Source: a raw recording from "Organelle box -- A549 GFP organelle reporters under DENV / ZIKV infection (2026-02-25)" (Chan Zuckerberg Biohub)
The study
Live A549 human lung adenocarcinoma cells, each well carrying one GFP-tagged organelle marker, are imaged in 3D every 6 hours on a spinning-disk confocal in two uninfected wells, one dengue-virus well and one Zika-virus well.

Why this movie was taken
It is one of 9 fields from dengue well C1, collected as part of a survey of organelle markers under infection; it was not chosen for what it shows. Left panel: GFP-tagged EDC4, a marker for P-bodies, as a maximum projection that may not span the cells' whole depth (gamma 0.7, fixed contrast; brightest parts can saturate). Right panel: label-free phase of the same field, one plane, reconstructed from brightfield. Scale 0.352 µm per pixel. Only 4 frames, at 0, 6, 12 and 18 h after the first frame; filming began a few hours after virus was added, exact delay and dose not given. No channel reports which cells are infected. Cells can move, divide or detach unseen between frames; bleaching, drift and focus are uncorrected. Fields of one well may overlap and are not independent replicates.

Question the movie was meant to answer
Do the distribution and brightness of EDC4-GFP, and the shape and number of cells, change or stay the same over 18 h in a dengue-exposed well?

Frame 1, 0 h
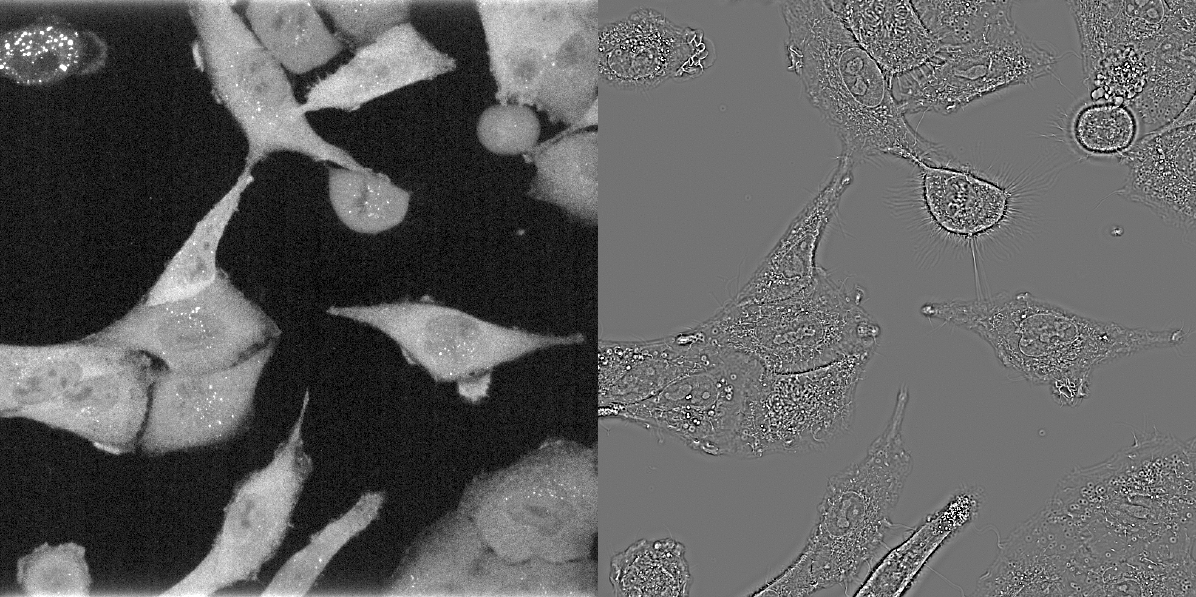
EDC4 is a large scaffold protein that helps bring the decapping enzyme DCP2 together with its activator DCP1, so that the 5' cap is removed and XRN1 can degrade the mRNA. It exchanges between the cytosol and P-bodies, condensates of repressed mRNA and decay proteins whose number follows translation, stress and the cell cycle. In other work, dengue RNA binds the P-body helicase DDX6, its 3' UTR stalls XRN1, and flaviviruses may interfere with P-body assembly (PMC10747610). This series asks whether the EDC4 pool shifts over 18 h in an exposed well. Which cells are infected is unknown.

At this point most cells hold EDC4-GFP largely as a diffuse cytoplasmic pool, somewhat dimmer in many nuclei, with a few to a few dozen small P-body-like puncta, often clustered near the nucleus. Most cells are spread or spindle-shaped and attached. One compact cell at the field's edge differs: its EDC4 sits in about 50 mostly large, bright foci over a depleted cytosol, perhaps from stress, early death or unusual expression. A spherical cell held by retraction fibres shows no clear puncta, which fits mitosis, when P-bodies usually dissolve, though its chromosomes are not resolved. A second, partly rounded cell with similar fibres is more clearly dividing: a band of short, chromosome-like rods crosses it and excludes EDC4, as a metaphase plate would. It still keeps P-body-like puncta, so dissolution seems late or incomplete here. Without an earlier frame, none of this can be assigned to virus.

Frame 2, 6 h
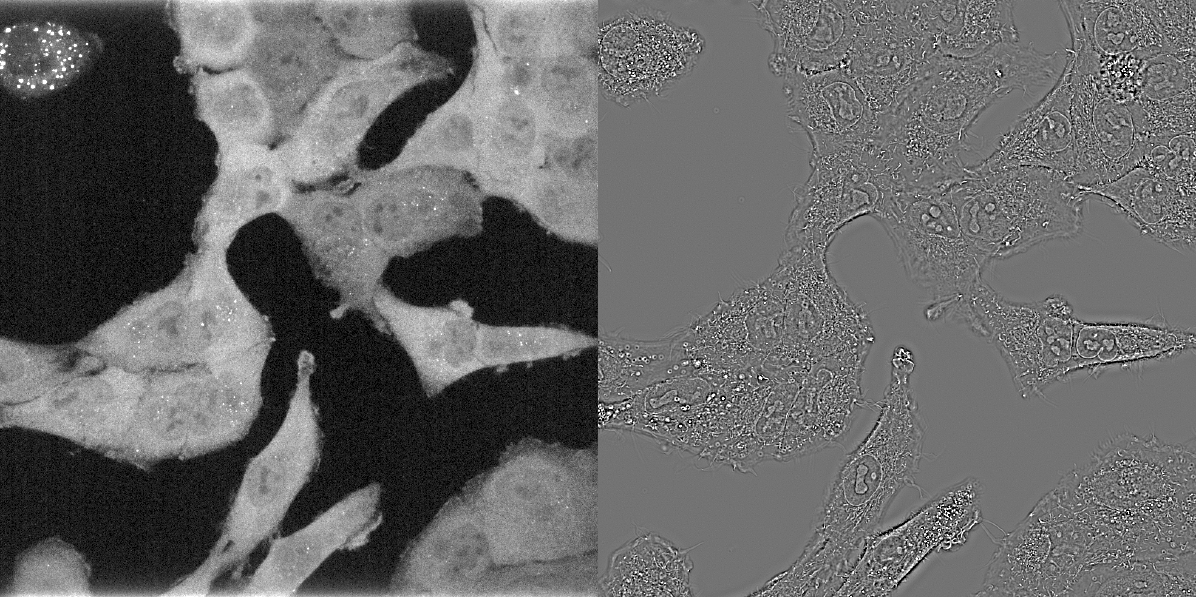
The culture keeps growing and spreading, with no general collapse of the EDC4 pool: cells now cover about half of the field, up from under two fifths. Both rounded cells are gone, and flattened cells now join neighbours into a more continuous sheet. Where the partly rounded cell with the chromosome-like band sat there is a pair of adjoining cells with equally dim EDC4 and clear nucleoli, as sister cells would have. Division is the likely source of this pair. The lone spindle cell's site also holds two abutting cells, each with its own nucleus; these are probably daughters too, though migration could also bring cells together in an unseen 6 h.

Both pairs contain small puncta; if they are daughters, P-bodies have re-formed after mitosis or partly lasted through it. Elsewhere P-bodies vary: several upper cells show few, while the cluster to their lower left keeps many. That mix could reflect cell cycle, translation or focal depth as easily as virus.

The compact cell still holds large, bright foci over a depleted cytosol. This persistence makes rapid death less likely and favours a stable stress or expression state.

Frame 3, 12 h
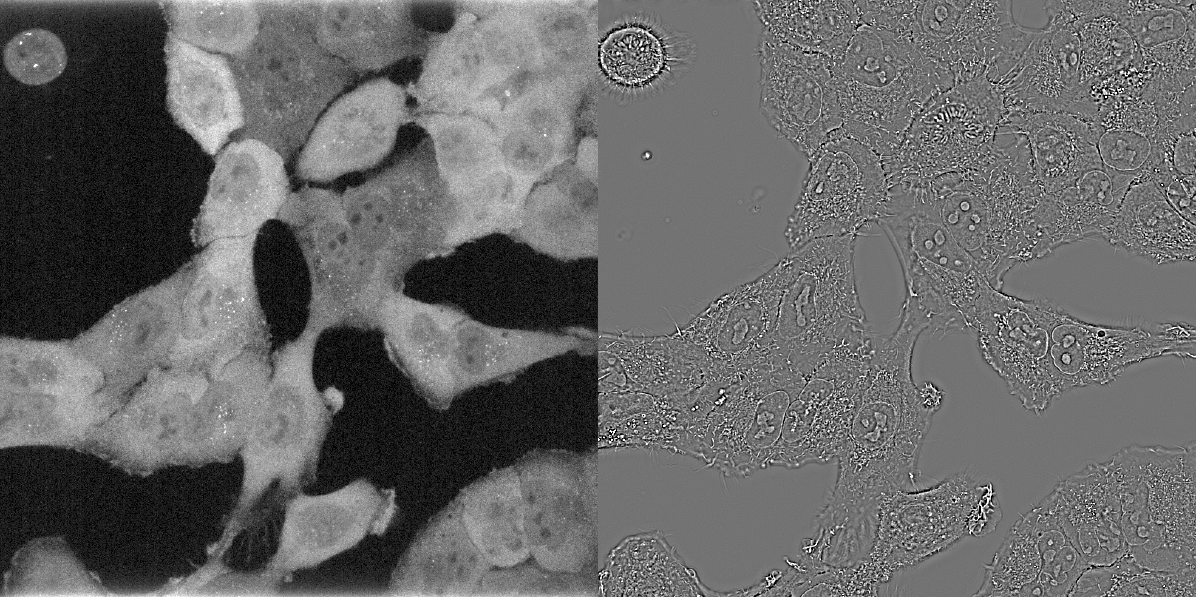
Two cells are now in mitosis, and the strongest EDC4 change goes with it. The compact, focus-rich cell has rounded into a sphere held by retraction fibres and has lost most of its EDC4 foci, from more than 50 to about ten, over a brighter diffuse pool. Radially arranged, chromosome-like rods fill part of the sphere, so release of EDC4 from condensates on mitotic entry is the best explanation, rather than early death. The earlier suggestion of a stable stress or expression state must allow that the foci are reversible.

In the upper sheet, a cell that had an ordinary nucleus with nucleoli at 6 h has pulled back into a compact lens shape. It now has no nuclear outline; short rods radiate in a rosette about 15 to 20 µm across, as condensed chromosomes do in prometaphase. Its EDC4 is nearly uniform, with no dimmer nucleus and only a few puncta, which fits mixing across a broken-down nuclear envelope. This cell is dividing while still fairly flat. A spindle cell below has spread and joined its neighbours, narrowing the open space.

The two presumed sister pairs stay attached. The dimmer pair has fewer distinct puncta, whereas the other pair and the lower-left cluster keep theirs. P-bodies thus vary cell by cell, without a sheet-wide loss that would point to dengue.

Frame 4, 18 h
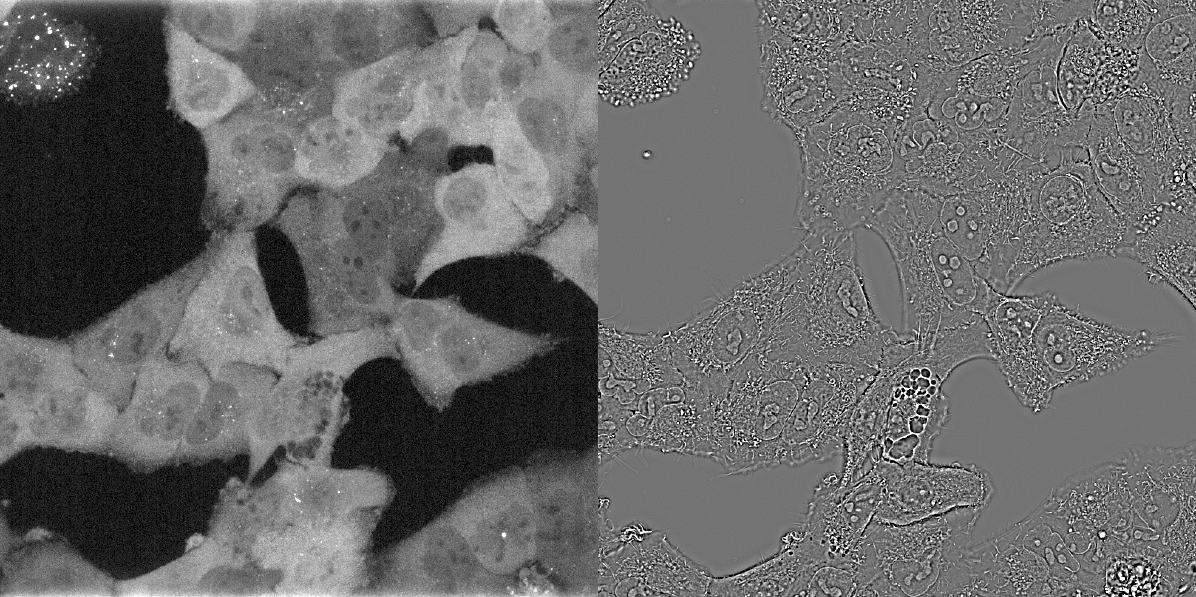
Both cells that were in mitosis appear to have finished dividing, and their EDC4 has taken opposite courses. At the field's edge, where the sphere with few foci stood, two abutting flat bodies now lie, each with its own nucleus, and many bright foci over a depleted cytosol sit on both sides of their border. These are probably daughters, cut off by the edge. Losing and regaining foci fits passage through mitosis, and their return suggests that a strong tendency to condense EDC4 outlasts division. Small blebs fringe the visible margin, so stress in these cells is not excluded.

The lens-shaped cell is replaced by two adjoining cells with bright EDC4 and lobed nuclei, as newly re-formed nuclei often are. Their EDC4 is diffuse, with few, small puncta.

The cell bridging the sheet's lower end, or one now in its place, has filled with clear vacuoles that exclude EDC4-GFP, mostly a few micrometres wide, the largest about 10 µm. They are probably swollen macropinosomes or endolysosomes. Flavivirus-induced vacuolation is known, especially with Zika (PMC7508361), but one cell cannot establish it here. A granular, blebbed body with EDC4 clumps has appeared at the lower edge, probably a dying cell or its remains.

Both earlier presumed sister pairs remain attached. Diffuse EDC4 still dominates, so 18 h of exposure brings no sheet-wide P-body loss.

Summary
EDC4 scaffolds mRNA decapping and exchanges between cytosol and P-bodies, condensates that in other work respond to translation, stress and cell cycle. Here most cells kept EDC4-GFP mainly diffuse, with variable small puncta, from 0 to 18 h. The culture meanwhile grew from scattered spindle and spread cells, covering about 38% of the field, into a more continuous sheet covering about 65%. Division contributed: a partly rounded cell with a chromosome-like plate at 0 h was replaced by a pair by 6 h, and a flat cell with a rosette of chromosome-like rods at 12 h was replaced by two cells with lobed nuclei at 18 h. No division was caught directly. The clearest EDC4 change was in one isolated cell. It held 50 or more foci over a depleted cytosol at 0 and 6 h, was a sphere with chromosome-like rods, diffuse EDC4 and about ten foci at 12 h, and at 18 h two abutting bodies, each with its own nucleus, held many foci again. Mitotic dissolution and re-condensation in daughters explains this best. By 18 h a cell bridging the sheet's lower end was strongly vacuolated, and one probably dying cell or its remains lay at the lower edge.

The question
Partly answered. Cells became more numerous and more joined, so the population did not collapse; division, migration and spreading all contribute. EDC4-GFP stayed predominantly cytoplasmic and diffuse. Its median brightness over the cells fell by roughly a fifth, but three uninfected fields fell by about 12 to 28%, so bleaching or thinner, spreading cells can explain this. Puncta outside the focus-rich cell fell by 6 h and partly recovered by 18 h, without a lasting loss; counts are noisy and could reflect focus or cell turnover. Uninfected fields likewise became more covered and kept mainly diffuse EDC4. Without an infection marker, and with only a few fields compared, neither stability nor change can be attributed to dengue.

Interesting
1. The focus-rich cell's large EDC4 foci largely dissolved when it rounded with chromosome-like rods, then reappeared in two probable daughters. This could mean an inherited bias toward condensation, from high scaffold expression or chronic stress; in other cells, by contrast, P-body number was not remembered between mother and daughters (PMC3534667). Reversibility is secure, mitosis likely, inheritance less so. Minute-scale imaging with a DNA marker, then DDX6, DCP1A and G3BP1 staining, would distinguish P-bodies from stress granules or tag aggregates.

2. A cell at the bridging cell's position gained large, EDC4-excluding vacuoles between 12 and 18 h. None like them were seen in three uninfected or two other dengue fields at 18 h, so they are rare, not a general response. The cause is unclear: macropinosomes, swollen endolysosomes or virus-induced vacuoles are possible. Dextran uptake, LAMP1 and ER markers, and dengue NS3 or double-stranded RNA staining would test these.

3. P-body loss in mitosis looked uneven. The partly rounded cell kept puncta beside its chromosome-like plate, while the sphere at 0 h showed none clearly. In other work most P-bodies vanish around nuclear envelope breakdown, occasionally some minutes after (PMC3534667). Late loss, or condensates resistant to mitotic release, could explain it. I am moderately confident. A DNA marker with minute-scale imaging and DCP1A staining would test it.

